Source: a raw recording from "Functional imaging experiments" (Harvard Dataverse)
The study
The authors image one mushroom body output neuron type (MBON03, MBON04 or MBON22) in 27 head-fixed adult Drosophila walking on an air-supported ball. Each fly has five 5-minute trials: alone, before, during, and 1 h and 2 h after a second fly enters; the alone trial is the control. The collection allows comparison across trials, neuron types and housing.

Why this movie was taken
It is trial 3 of 5 for one female, inferred to be single-housed, with the second fly just let into the arena. Neurites of MBON03 (MBON-beta'2mp) express GCaMP6s and tdTomato. Three panels show one two-photon plane: top, GCaMP6s (green, calcium); middle, GCaMP6s dF/F, black (0 or less) through purple and orange to pale yellow (4 or more), F0 being each pixel's 20th percentile; bottom, tdTomato (magenta, calcium-insensitive). 300 frames, 1 s apart, each the mean of 8 raw frames; 0.311 µm/pixel; orientation unknown. There is no timed stimulus, and walking and encounters are not shown. Images are rigidly aligned and smoothed, with exposed edges filled by reflection. Focal drift, deformation and bleaching are uncorrected, so changes shared with tdTomato may not be calcium. The authors excluded the first minute because of a possible effect of laser-scan onset.

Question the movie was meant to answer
Does calcium signal in MBON03 neurites change during this trial, and if so when, where, and independently of tdTomato?

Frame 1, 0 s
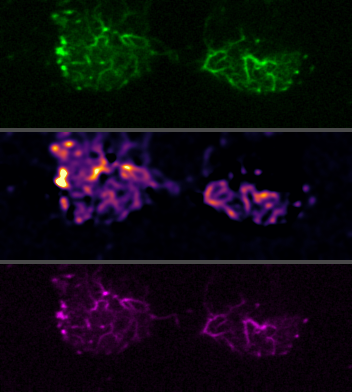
The two arbors are probably the left and right MBON03 neurites, lying on either side of the midline at the tips of the mushroom body's horizontal lobes. From other work, each hemisphere has one such glutamatergic neuron. Its dendrites in the β'2 compartment collect cholinergic input from Kenyon cells, which carry sparse sensory codes, while dopamine from PAM neurons adjusts those synapses, and its axon carries the result to neuropils outside the lobes that help steer approach and avoidance. When input depolarises the neurites, calcium enters and GCaMP6s brightens, whereas tdTomato only reports where membrane and cytoplasm are in the plane. The trial asks whether a newly arrived fly changes this output.

Both arbors start above their own low baseline: dF/F is raised along thick branches and much of the fine mesh, and saturates in a cluster of swellings at the outer edge of the larger arbor, possibly boutons or dendritic varicosities. The same branches and swellings are bright in tdTomato, so raw GCaMP brightness partly reflects neurite thickness and focus. The high dF/F could be real calcium, a response to laser onset, or signal later lost to bleaching or drift. One frame cannot separate these, or tie the state to the other fly.

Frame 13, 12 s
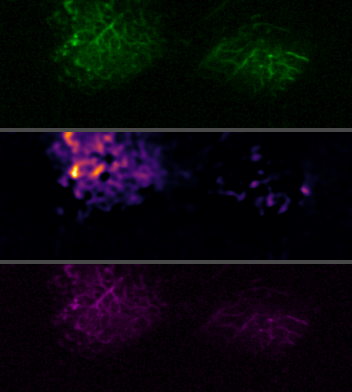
MBON03 calcium probably rises within one to two seconds of scan start in both arbors, then eases before the brain moves. With branch layout unchanged, GCaMP6s brightens by roughly a quarter in the larger arbor's mesh and more in the smaller by 2 s, while tdTomato gains at most a tenth. Relative to tdTomato the gain is nearly equal in the two arbors, about 30%, and part of it is lost by 8 s while tdTomato barely changes. Focus is therefore a poor explanation. The same rise opens the other four trials of this fly, including the alone trial, so a response to laser-scan onset, either neural or in the indicator itself, is more likely than a response to the other fly.

The larger change after this is mechanical: between 8 and 12 s the brain shifts, probably along the focal axis, and a different slice of both arbors enters the plane. The looped and hooked thick branches of the smaller arbor give way to finer, straighter ones, and a diagonal branch appears in the larger arbor. tdTomato shows the same replacement and also dims, so the near-collapse of dF/F in the smaller arbor cannot be read as falling calcium. The fly's own movement could displace the brain this way, but its behaviour is not shown.

The high starting dF/F on the thick branches is also partly positional: they probably lie outside the plane that sets much of the baseline.

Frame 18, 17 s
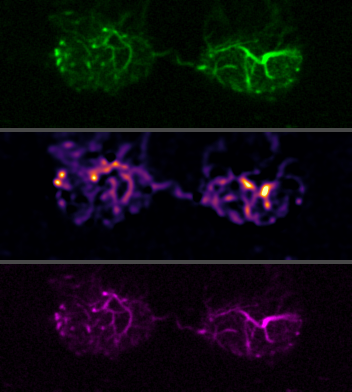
The brain moves a little further and then swings back, so the plane cuts different parts of the same neurites; this is still mainly movement rather than a calcium response. Through 13-14 s the smaller arbor thins to a few faint branches in both GCaMP6s and tdTomato. By 15 s both arbors have returned to their 11 s layout, and at 16 s the larger one closely matches the start, so the displacement is largely reversible. A second later the plane has passed slightly beyond it: a thick forked branch enters the smaller arbor and curved branches enter the larger one. The recovery of tdTomato argues against bleaching as the cause of the earlier dimming.

A thin process now spans the gap between the arbors, in both channels. It is probably an MBON03 neurite crossing the midline. In other work each MBON-β'2mp arborises in β'2mp on the side opposite its cell body and sends a minor axon back to the cell-body side (PMC4273437), so it could be the neurite reaching the dendrites or that minor axon; one plane cannot tell.

dF/F peaks on the fork, where tdTomato also brightens. Relative to tdTomato the mesh does not gain GCaMP6s here, and in the larger arbor it loses some, so no calcium rise is evident.

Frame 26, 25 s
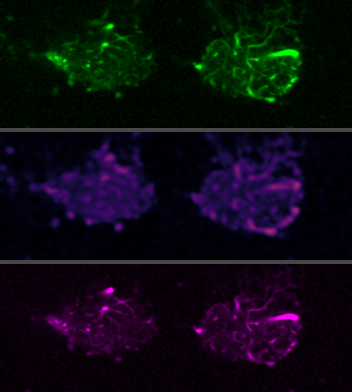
MBON03 calcium probably rises briefly in both arbors between two movements of the brain. The brain holds nearly still from 17 to 20 s, then jumps at 21 s: the larger arbor changes slice first, while the smaller one keeps its fork through 22 s, so the tissue probably tilts or deforms as well as shifting in depth. From 21 to 23 s the same branches stay in the plane and tdTomato holds or dims slightly, yet GCaMP6s brightens across both meshes. Relative to tdTomato it gains about a third in the larger arbor and about a fifth in the smaller. Renewed input opening calcium channels would fit a rise this quick; a new slice would not.

By 24-25 s a different slice enters. The fork gives way to a single thick limb amid curled fine neurites, and the midline process leaves the plane except for a bright stump, all in tdTomato too. dF/F loses its hot spots in that step, so the peaks on the fork and branches were largely positional. What remains is a low, fairly even elevation across both arbors. It is still above the 21 s level relative to tdTomato in the larger arbor, so calcium there is probably easing from the rise rather than already at rest.

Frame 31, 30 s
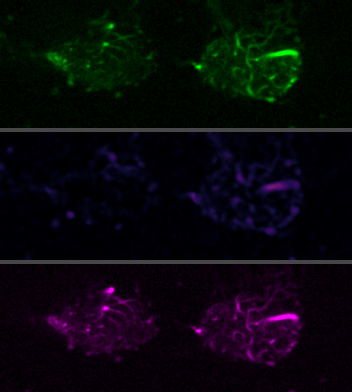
MBON03 calcium probably falls in both arbors here, in a nearly constant slice. From 25 to 30 s GCaMP6s fades in the fine mesh while tdTomato keeps nearly the same brightness and branch layout. Relative to tdTomato, GCaMP6s drops by about 40% in the larger arbor and about 20% in the smaller. The two fall together, and the smaller one simply changes less; the larger arbor's dF/F is near baseline by 29-30 s.

Pumps and exchangers probably clear calcium faster than entry replaces it as depolarisation wanes. In other neurons GCaMP6s usually decays within a second or two, so a fall over several seconds suggests gradually weakening input or firing. Whether that reflects recovery from laser onset or the other fly is unknown. The even elevation at 25 s therefore looks largely like calcium; bleaching would need to be unusually abrupt.

Movement still adds local effects: at 27 s a small shift briefly raises dF/F along the smaller arbor's outer rim, and the thick limb's remaining peak is probably positional.

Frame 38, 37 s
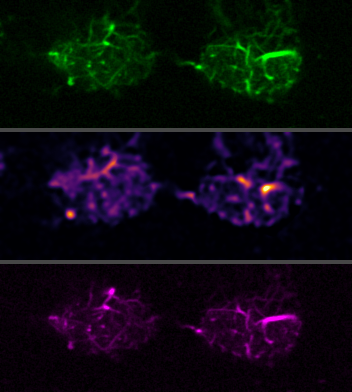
MBON03 calcium probably rises again in both arbors over about four seconds, as the brain moves out and partly back. Through 32-34 s a deeper or shallower slice enters: a hooked branch joins the smaller arbor's thick limb and curved branches appear in the larger arbor, all in tdTomato too, so the first dF/F peaks there are largely positional. GCaMP6s in the fine mesh starts to gain on tdTomato from about 33-34 s. By 36 s, when the plane is closest to its 30 s layout again, both meshes are clearly brighter than at 30 s, and the larger arbor is still climbing at 37 s although the hook has begun to return. tdTomato does not brighten to match.

A rise this widespread would fit renewed depolarisation spreading through the neurites, with shared input or modulation a possible reason for both arbors responding. It also weakens bleaching as an explanation for the fall by 30 s, since bleaching would not reverse. The limb junction, forked branch and isolated outer swelling remain poor calcium measures because the plane still differs slightly. The trigger is unknown.

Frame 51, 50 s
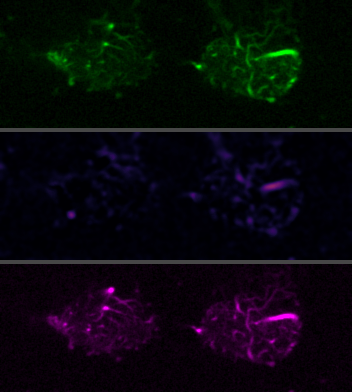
MBON03 calcium probably stays raised until about 43 s and then falls steadily in both arbors over some seven seconds. From 37 to 43 s GCaMP6s dF/F remains elevated across the fine mesh, unevenly. The dip in the larger arbor at 39 s and rebound at 41 s accompany a small shift of the plane, so they are not clear calcium events. From 43 to 50 s the slice changes little and tdTomato dims only slightly, while GCaMP6s loses over a third relative to tdTomato in the larger arbor and about a quarter in the smaller; by 50 s the larger arbor is near baseline.

A slight change of slice enters at 48-50 s, but the layout resembles that at 39 s, when dF/F was higher; position alone is therefore a poor explanation. The parallel fall suggests that shared drive to the two neurons wanes and calcium clearance overtakes entry. With the earlier fall and rise, this makes slow, reversible fluctuation more likely than bleaching or a single laser-onset response. The thick limb's residual dF/F remains ambiguous, and no trigger is visible.

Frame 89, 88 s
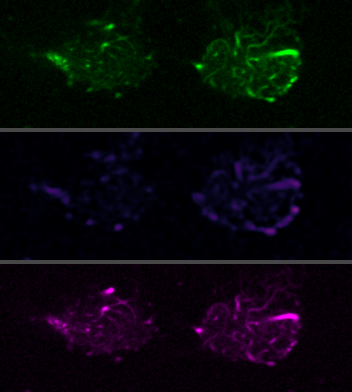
MBON03 calcium probably rises and falls in both arbors twice, with the smaller one peaking later each time. At 50, 56, 82 and 85 s the plane cuts nearly the same branches and tdTomato changes little. GCaMP6s gains across both meshes by 54-55 s; the larger arbor fades from 56 s, while the smaller holds to about 58 s, and both are low by 62 s. A weaker rise comes near 66-68 s. The strongest follows at 80-85 s: the larger arbor peaks at 82-83 s and the smaller only at 85 s, when its whole mesh is raised above the larger arbor's in dF/F. Both then decline, the larger nearer baseline by 87-88 s.

The parallel rises fit shared drive, from fluctuating Kenyon cell input or modulation, and the lag of two to three seconds suggests that input or clearance differs between the two neurons. The 80-85 s rise comes after the first minute, making laser onset an unlikely cause.

At 63 s and again at 79 s the brain is displaced, bringing back the midline process and the fork, so those peaks are positional. Each displacement is followed within a few seconds by a rise, but behaviour is not shown and nothing links these events to the other fly.

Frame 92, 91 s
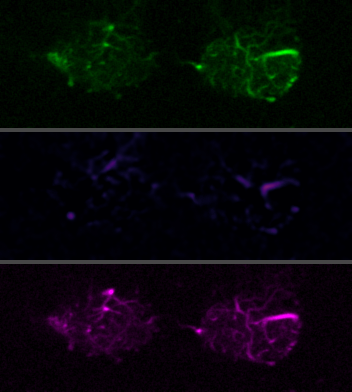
MBON03 calcium is probably low in both arbors by the end of this interval, after a gentle continuation of the earlier fall and then an abrupt shift of the brain. From 88 to 89 s, with nearly the same branches in the plane, GCaMP6s dF/F eases across the smaller arbor's mesh while tdTomato changes little, which would fit calcium clearance slightly outpacing entry. At 90 s the rim swellings stand out as the interior darkens, with the slice edging further away.

By 91 s the plane has jumped: the midline process re-emerges, a hooked branch joins the thick limb, and forked branches appear in the larger arbor, all in tdTomato too. The rim peaks mostly vanish in that one second, so they were probably largely positional, as the new peaks on the hook and forks are. The fine mesh remains plain in tdTomato yet sits near its GCaMP6s baseline in both arbors, making low calcium more likely than mere loss of focus. No trigger is visible.

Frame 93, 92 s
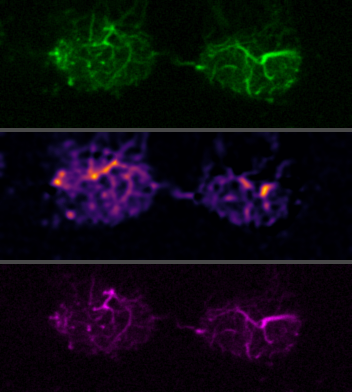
MBON03 calcium probably rises in both arbors within one second, more strongly in the larger one, as the brain shifts again. GCaMP6s dF/F goes from near baseline to raised across almost the whole fine mesh of the larger arbor and, more patchily, the smaller one. Over the whole larger arbor GCaMP6s nearly doubles while tdTomato gains only about a tenth; in the smaller it brightens by over a quarter while tdTomato dims slightly. A new slice alone should not brighten only the calcium channel so widely.

The sharpest peaks are less trustworthy: the forked limb in the smaller arbor and the angled and curved branches in the larger one also enter in tdTomato, as does more of the midline process. The larger arbor's outer swellings gain dF/F too, and calcium may contribute there.

This onset is faster than the earlier rise at 33-37 s and would fit a brief burst of shared synaptic input opening calcium channels throughout the neurites. Its coincidence with displacement raises the possibility of movement-related drive, but behaviour is not shown.

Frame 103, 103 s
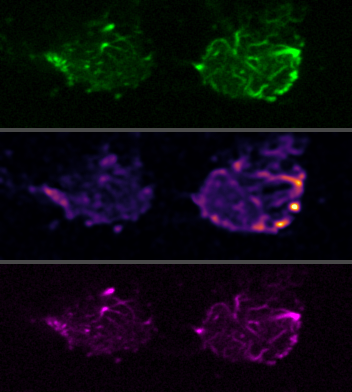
MBON03 calcium probably stays high to about 97 s, then declines in both arbors, more in the larger one. From 95 to 100 s the brain is nearly still: tdTomato keeps its branches and brightness while GCaMP6s dF/F fades across the fine mesh from about 97 s. A fall over about four seconds fits waning drive, with clearance overtaking calcium entry, as in the earlier declines.

At 101 s the plane jumps back almost to its 92 s slice. The fork and angled-branch peaks return in the same places, confirming that they are largely positional, yet the larger arbor's mesh is dimmer than at 92 s. This matched slice supports a real calcium rise then.

By 103 s the brain has moved to a different depth, resembling 88-90 s. Swellings along the smaller arbor's rim and the larger arbor's outer cluster enter in tdTomato too, so their peaks are mostly positional. Both meshes remain well above their 90 s level at a similar depth. The larger arbor is still easing, whereas the smaller one's decline has halted or slightly reversed, even relative to tdTomato, so the two neurons may be parting here.

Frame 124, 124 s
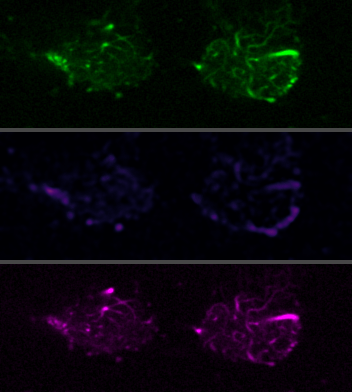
MBON03 calcium probably peaks twice and then falls in both arbors, largely in step. The larger arbor is lowest at about 104 s, while the smaller one is still raised; both then brighten to a peak at 107-108 s, ease by about 112 s, rise again at 114-115 s and fall together from 116 to about 120 s. A small shift accompanies the first peak, but tdTomato changes far less than GCaMP6s, and the second peak and its decline come in a steadier slice. The larger arbor swings more widely at both peaks. Repeated bouts of shared excitation, with clearance between them, would fit, and the larger arbor's deeper dip at 104 s suggests that drive is not wholly shared.

By 124 s, after a slight bump at 121 s, both meshes are moderately low, the larger still above its level just before the abrupt rise at 92 s.

The smaller arbor's sharp rim peaks at 103 s weaken as the straight thick limb enters in tdTomato, confirming they were largely positional; small shifts revive some by 108 and 117 s. The slices at 107 and 124 s nearly match, with similar tdTomato, yet mesh, limb and rim all lose dF/F. No trigger is visible.

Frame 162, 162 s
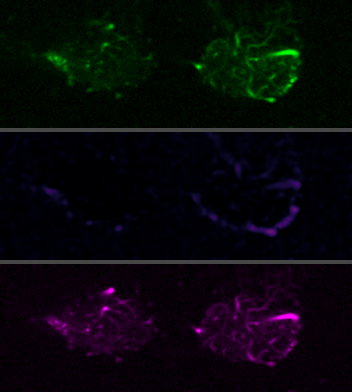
MBON03 calcium probably rises and falls twice in both arbors, each time fading first in the larger one. Both meshes dim further by 127-132 s, so 124 s was not the low point. After a brief displacement at 133-134 s, GCaMP6s brightens across both meshes to a peak at 137-139 s without a matching tdTomato gain, although a slight change of slice makes the limb's inner peak partly positional. By 143 s the larger arbor has largely faded while the smaller one stays raised, and both are low by 147 s. A weaker rise follows at 152-155 s in both, gone by 162 s.

The smaller arbor's layout nearly matches at 130, 143, 156 and 162 s, yet its mesh goes from low to high, moderate and low again. Its rim also peaks at 143 s, so calcium probably adds to a signal I had treated as mostly positional. The lag of a few seconds between arbors suggests shared drive with partly separate input or clearance.

At 149 s displacement brings back the midline process and hooked limb. Both meshes look low there, as they already did in the steadier slice before it, so calcium was probably low. No trigger is visible.

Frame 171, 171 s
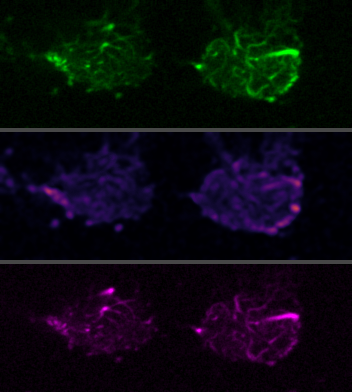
MBON03 calcium probably rises in both arbors together over about eight seconds, starting from a low at 163 s. GCaMP6s dF/F shows first in the smaller arbor, by 164-165 s, but relative to tdTomato both meshes have gained by about the same proportion then. They climb in parallel to 168-169 s, ease slightly at 170 s and are broadly raised by 171 s, the larger arbor having gained somewhat more overall. tdTomato keeps nearly the same branches without matching brightening, so focus alone is a poor explanation. Renewed excitatory input or modulation reaching both neurons, with calcium entry outpacing clearance, would fit.

The rim and outer-cluster peaks follow a different course, surging at 165 and 168 s and easing at 167 and 169 s while the mesh changes more gradually. Small shifts in depth probably cause much of that flicker, so the mesh is the safer readout. The rise also argues against bleaching as the cause of the preceding low. No trigger is visible.

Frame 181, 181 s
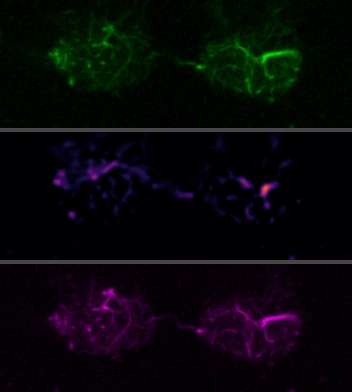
MBON03 calcium probably climbs for one more second in the larger arbor and then falls in both over about seven. The larger arbor peaks at 172 s, when the smaller is already level; relative to tdTomato both decline from 173 s, steeply to 174-175 s and then more slowly, and both interiors are near baseline by 179-180 s. tdTomato keeps similar branches and brightness, and the 171 and 178 s slices are close, so focus alone is a poor explanation. Waning excitation with continued clearance would fit, and the near-parallel fall suggests drive common to the two neurons, with the larger arbor swinging more.

The rim and outer-cluster swellings dim at 173-174 s and return from 176 s as the interior darkens and rim beads sharpen in tdTomato, so small depth changes probably dominate there.

By 181 s the brain has jumped, bringing the midline process and forked limb back in both channels. Those peaks are largely positional, while the surrounding mesh stays dark despite clear tdTomato, so calcium probably remains low. No trigger is visible.

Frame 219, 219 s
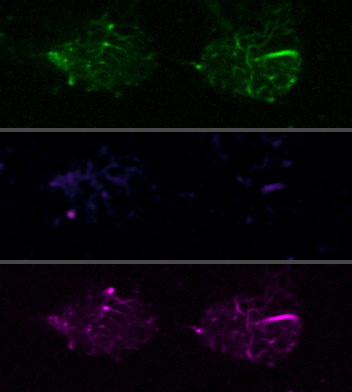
MBON03 calcium probably follows different courses in the two arbors before falling to near baseline in both, the lowest state of the trial so far. The brain first leaves its displaced position: by 187 s the midline process is gone and a straight limb and rim beads have entered in tdTomato, so the new peaks there are partly positional. At 192 s the plane briefly jumps back to the forked limb and returns within a second. The larger arbor's mesh rises across that movement, peaks around 198 s and stays raised to about 204 s, whereas the smaller arbor has only a slight rise near 191 s and then eases. The 187 and 198 s slices nearly match, so this split is not simply position; input reaching one neuron more strongly would fit.

Both arbors then decline. By 213-217 s mesh, rim and outer cluster have nearly all lost dF/F while tdTomato keeps its branches and much of its brightness. The rim and cluster therefore probably carry calcium as well as positional signal. By 219 s the larger arbor partly recovers, patchily and with a sharp peak in its isolated swelling; a small depth shift may contribute. The smaller arbor stays low apart from its limb. Bleaching alone cannot explain the recovery, and no trigger is visible.

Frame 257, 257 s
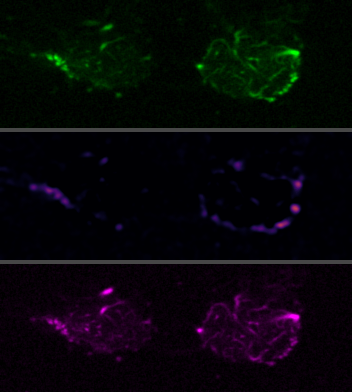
MBON03 calcium probably rises in both arbors from about 222 s, fluctuates well above baseline for half a minute and then falls in both. The plane cuts almost the same branches at 219 and 232 s with similar tdTomato, yet dF/F spreads across the larger arbor's mesh and, more weakly, the smaller one's. Relative to tdTomato both reach a high near 233-237 s. Renewed excitatory input or modulation would fit. The isolated swelling peaks at 219 and 232 s and fades at 225 s as the slice changes, so its peak at 219 s was probably largely positional.

By 238 s a depth shift brings the outer cluster and rim beads into sharper focus in both channels; the larger mesh looks patchier there but is still moderately raised. Both meshes dip at 240 s. The larger then rebounds strongly by 242-246 s, after a small displacement, while the smaller recovers only slowly and partly, so drive is probably not fully shared. The larger dips again at 249 s and is raised at 251-252 s.

From 252 s both decline. At 257 s the slice is close to that at 238 s and tdTomato remains clear, but mesh, cluster and rim all have less dF/F. This matched loss suggests that calcium falls in the swellings too, with their remaining peaks partly positional. No trigger is visible.

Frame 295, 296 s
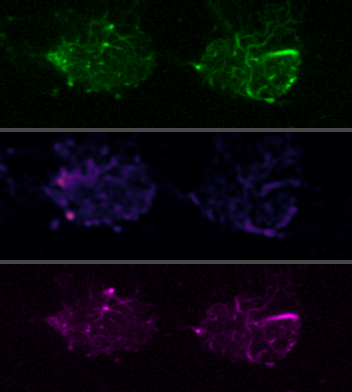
MBON03 calcium probably rises modestly, then strongly, falls, and is rising again by 296 s. A weak rise in both arbors near 263-264 s fades by 270 s. The brain shifts at 272-273 s, and the larger arbor's mesh then brightens from 275 s while the smaller interior stays low. The larger peaks at 278 s, its highest relative to tdTomato since 97 s, and the smaller follows to a peak at 280 s. At 278 s the slice nearly matches that at 270 s, so position cannot explain the rise. By 283 s the larger has faded while the smaller is still brighter than in the matching slice at 257 s. The smaller neuron thus follows by about two seconds and holds longer; shared excitatory input or modulation with partly separate timing or clearance would fit. The rim and outer-cluster peaks recur with that slice, so they are largely positional.

Both meshes are low from about 287 to 294 s. At 289-290 s displacement brings back the midline process and hooked limb in both channels, but the low persists through several slices, so calcium is probably low. Over the last two seconds GCaMP6s brightens across both meshes, more in the larger, with a smaller tdTomato gain. The late recovery argues against cumulative bleaching, and no trigger is visible.

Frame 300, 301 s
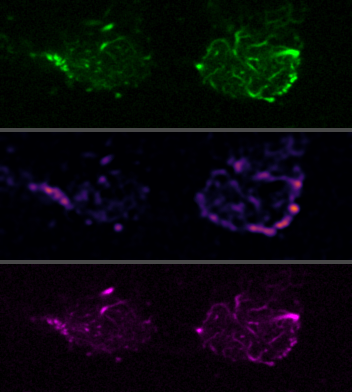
MBON03 calcium probably eases in the larger arbor over the last few seconds, while the smaller arbor holds its level. The brain first shifts in depth between 296 and 297 s, bringing the outer cluster and rim beads into sharper focus in tdTomato as well, so their new dF/F peaks are largely positional; the isolated swelling's peak disappears with the same shift. From 298 to 301 s the slice is nearly constant and tdTomato changes little. The larger arbor's mesh declines slowly at first and mostly in the final second, ending lower but still above the baseline it had at 294 s. The smaller interior is highest near 299 s and barely falls. Waning excitation in the larger arbor's neuron, with continued clearance, would fit; uniform bleaching or drift is a poor explanation. With so few frames left, a lasting split cannot be told from the lag seen earlier.

Over the trial, the mesh supports repeated, reversible calcium fluctuations independent of tdTomato, mostly shared by the two arbors but differing in size and sometimes in timing. Many of the sharp peaks come from movement. Nothing here ties the fluctuations to the second fly; that needs behaviour and the alone trial.

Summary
The two MBON03 arbors, probably one neuron per hemisphere, pool Kenyon cell input in β'2. In other work, dopamine adjusts those synapses and MBON output biases approach or avoidance (PMC4273436). Depolarisation should let calcium in, and pumps and exchangers clear it. Here, fine-mesh calcium rose at scan onset, rose again at 21-23 s, and then probably fluctuated to the end of the trial, over seconds to tens of seconds. It fell by 30 s, rose by 37 s, fell from 43 to 50 s, and peaked near 54 and 82-85 s. The largest later rise began abruptly at 92 s and declined from 97 s. Further peaks came at 107-108, 114-115, 137-139, 171-172, 233-237 and 278-280 s, and the deepest low at 213-217 s. The arbors mostly rose and fell together (correlation about 0.85 after the first minute, no overall lag). The larger swung more, and it rose almost alone at 193-204 and 275-277 s. The brain also moved repeatedly in depth, replacing thick branches, swellings and the midline process in both channels, so many sharp dF/F peaks reflect position. tdTomato dims slowly, so some bleaching is likely, but it cannot explain the recoveries.

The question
Largely answered for this plane. MBON03 calcium very probably changes independently of tdTomato, across the fine mesh of both arbors. The best matched pair is 92 and 181 s: nearly the same branches and similar tdTomato, yet the mesh is broadly raised at 92 s and near baseline at 181 s, especially in the larger arbor. Steady slices show falls directly at 25-30, 43-50 and 97-100 s, and rises at 21-23 and 163-171 s. After the first minute, which slice is in view predicts almost none of the GCaMP6s-to-tdTomato variation. Peaks on forks, limbs, rim and outer cluster are largely or partly positional.

The second fly cannot be credited. The alone and before trials of the same fly show the same kind of shared, seconds-long fluctuation. Its size here is close to the before trial and above the alone trial, in one fly with one trial each. The rise in the first two seconds opens all five trials, so it is probably a scan-onset effect.

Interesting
1. The two neurons share most of their fluctuation, but the larger arbor changes more and sometimes acts alone, as at 193-204 s; the smaller sometimes peaks two to three seconds later, as at 85 and 280 s. Shared drive with partly separate input, dopamine or clearance could explain this. Confidence is high for the covariation and moderate for the differences, since tilt gives each arbor a different slice. Volumetric imaging with tdTomato-normalised cross-correlation would test it.

2. The brain returns to a few recurring positions, as at 79, 92, 101 and 181 s. A repeated posture or muscle action could cause this. Confidence is high for the recurrence, low for the cause. Synchronised video of legs, proboscis and abdomen would test it.

3. Displacements tend to be followed by calcium rises. After the first minute, the two arbors' mean signal relative to tdTomato is higher a few seconds after 11 of 15 displacements than just before them, by about 12% on average, more than at randomly shifted times; 181 s is an exception. The other four trials lean the same way, but none exceeds chance alone. Movement-related input might therefore reach MBON03. Confidence is low to moderate, from few events in one fly. Aligning calcium to displacements and to walking, in volumes and across all trials, would test it.

